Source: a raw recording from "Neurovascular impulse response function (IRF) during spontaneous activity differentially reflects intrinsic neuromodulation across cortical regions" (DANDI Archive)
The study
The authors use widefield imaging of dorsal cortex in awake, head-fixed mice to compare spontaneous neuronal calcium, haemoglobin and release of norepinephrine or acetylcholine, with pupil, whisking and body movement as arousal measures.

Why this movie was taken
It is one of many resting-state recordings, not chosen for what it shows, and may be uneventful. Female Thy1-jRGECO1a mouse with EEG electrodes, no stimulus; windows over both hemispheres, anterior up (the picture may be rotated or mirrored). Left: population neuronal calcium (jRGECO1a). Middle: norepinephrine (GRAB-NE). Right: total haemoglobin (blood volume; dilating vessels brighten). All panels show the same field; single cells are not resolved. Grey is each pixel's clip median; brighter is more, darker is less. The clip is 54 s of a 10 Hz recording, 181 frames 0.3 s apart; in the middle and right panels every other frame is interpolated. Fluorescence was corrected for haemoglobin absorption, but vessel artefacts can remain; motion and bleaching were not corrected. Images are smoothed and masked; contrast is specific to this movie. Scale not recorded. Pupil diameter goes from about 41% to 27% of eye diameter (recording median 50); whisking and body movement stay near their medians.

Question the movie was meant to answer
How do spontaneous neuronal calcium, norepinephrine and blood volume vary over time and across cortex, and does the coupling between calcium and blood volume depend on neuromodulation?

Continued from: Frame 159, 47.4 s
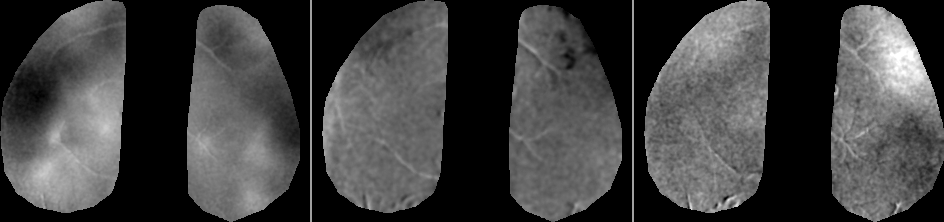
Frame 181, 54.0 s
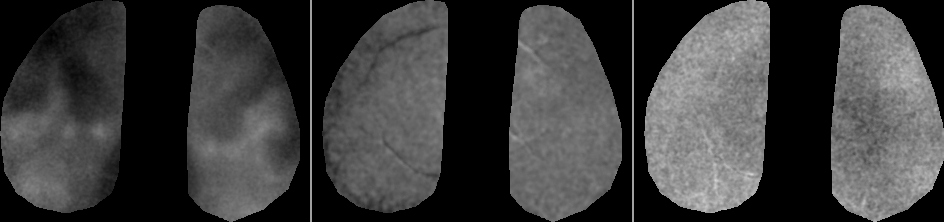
Neurons across most of both hemispheres fall nearly silent by 48.6 s, probably in another down state, sparing a lateral patch on one side and posterior cortex on both. Calcium then recovers, surges along matching lateral margins at 50.4-50.7 s, and shifts anteriorly and laterally by 52.8 s. At 54.0 s anterior cortex of one hemisphere is silent beside active mid-to-posterior cortex, with an arc of activity opposite. This continues the slow alternation expected at low arousal.

Blood fills at 49.5 s, wanes and refills by 51.9 s. The anterolateral cortex that fired at 46.5 s keeps its blood until 49.5 s, supporting local neurovascular coupling. The lateral surges at 50.4-50.7 s fall in a cortex-wide dip, yet by 51.0 s their territory is fuller than the rest, so local dilation probably continues beneath the shared swing.

GRAB-NE stays well below the level of the opening seconds, fluctuating around the same low value as at 47.4 s, which fits sustained low norepinephrine as the pupil constricts; bleaching could add to this. A brief rise near 50.4 s accompanies the blood dip, as a small norepinephrine pulse would predict. At the end vessels are dark in the fuller hemisphere but bright in the emptier one, so the vessel lines themselves still carry residual absorption or movement.

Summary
Excitatory neurons across dorsal cortex generate spontaneous waves of firing, while arterioles, driven by local activity and by shared signals, adjust blood volume. In this quietly resting, probably drowsy mouse, calcium surges moved through both hemispheres, front to back at 5.7-7.8 s and 38.1-40.2 s but sometimes otherwise. Surges often gave way within about a second to sharply bounded depressions, probably down states, widest at 32.4, 46.2 and 48.6 s. The hemispheres usually fired at matched sites but sometimes diverged (19.8, 30.3 s).

Blood volume combined two patterns. A shared one rose and fell across both hemispheres, often every 2-4 s, deepest at 4.8 and 7.2 s and later shallower. A local one followed the neurons beneath it by 0.6-1.2 s. Branches brightening and fading in place suggest arteriole dilation and constriction.

GRAB-NE declined by about 3% over the clip as the pupil constricted, mostly before 30 s, so norepinephrine release probably waned. On top of this it repeatedly rose as blood left (4.8, 31.2 s) and fell during filling (23.1, 40.8 s). Vessel lines in GRAB-NE carry residual absorption or movement.

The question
Partly answered. Calcium varies fastest and most locally. Once the shared swing is removed, blood tracks local calcium consistently (correlation about 0.6 at 0.6-1.2 s), after silence as much as after firing; the surges at 19.8 and 50.7 s also drew or kept blood locally beneath a cortex-wide fall, although the intense patch at 16.8 s did not. The shared swing instead opposes GRAB-NE (correlation -0.8 within 0.6 s), and calcium explains little of it. Absorption alone is an unlikely reason: in another mouse with a sensor that cannot respond to norepinephrine, larger blood swings left almost no such opposition, and here the two sometimes part (GRAB-NE falls without a net blood change at 15.0-16.8 s and stays level during the filling to 30.0 s). Norepinephrine constricting arterioles fits, but which change leads is unresolved, and some local opposition may be absorption. Other work in mouse visual cortex also splits blood into local and global parts, the global part following pupil size (PMC4922613). Whether coupling depends on neuromodulation is only hinted at: as GRAB-NE fell, shared swings shrank and local coupling tightened slightly, but time and arousal changed together and acetylcholine is not imaged.

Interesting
1. Silence moves blood as reliably as firing does. Local emptying follows depressed calcium by about a second at 33.6, 42.6 and 47.4 s, and the relation between local calcium and blood has the same slope (about 0.2 µM per 1%) for depressions and surges. Tonic firing may hold arterioles partly open. Confidence is moderate. Test by silencing and driving cortex optogenetically.

2. Down states have sharp borders beside active cortex, with anterolateral margins firing around central silence in both hemispheres (32.4, 36.9 s). This could be local, sleep-like silence shaped by callosal or thalamic input. Confidence is moderate for bounded depressions, low for mechanism. Test with the EEG, laminar recordings and callosal or thalamic inactivation.

3. Shared blood swings recur faster than typical 0.1 Hz vasomotion and oppose norepinephrine. Brief locus coeruleus bursts constricting arterioles could explain both, but breathing-linked pressure and aliased heartbeat remain possible. Confidence is moderate for recurrence and opposition, low for cause. Image faster while recording respiration, ECG and blood pressure, compare with mutant-sensor mice at the same arousal, and silence the locus coeruleus or block adrenergic receptors.

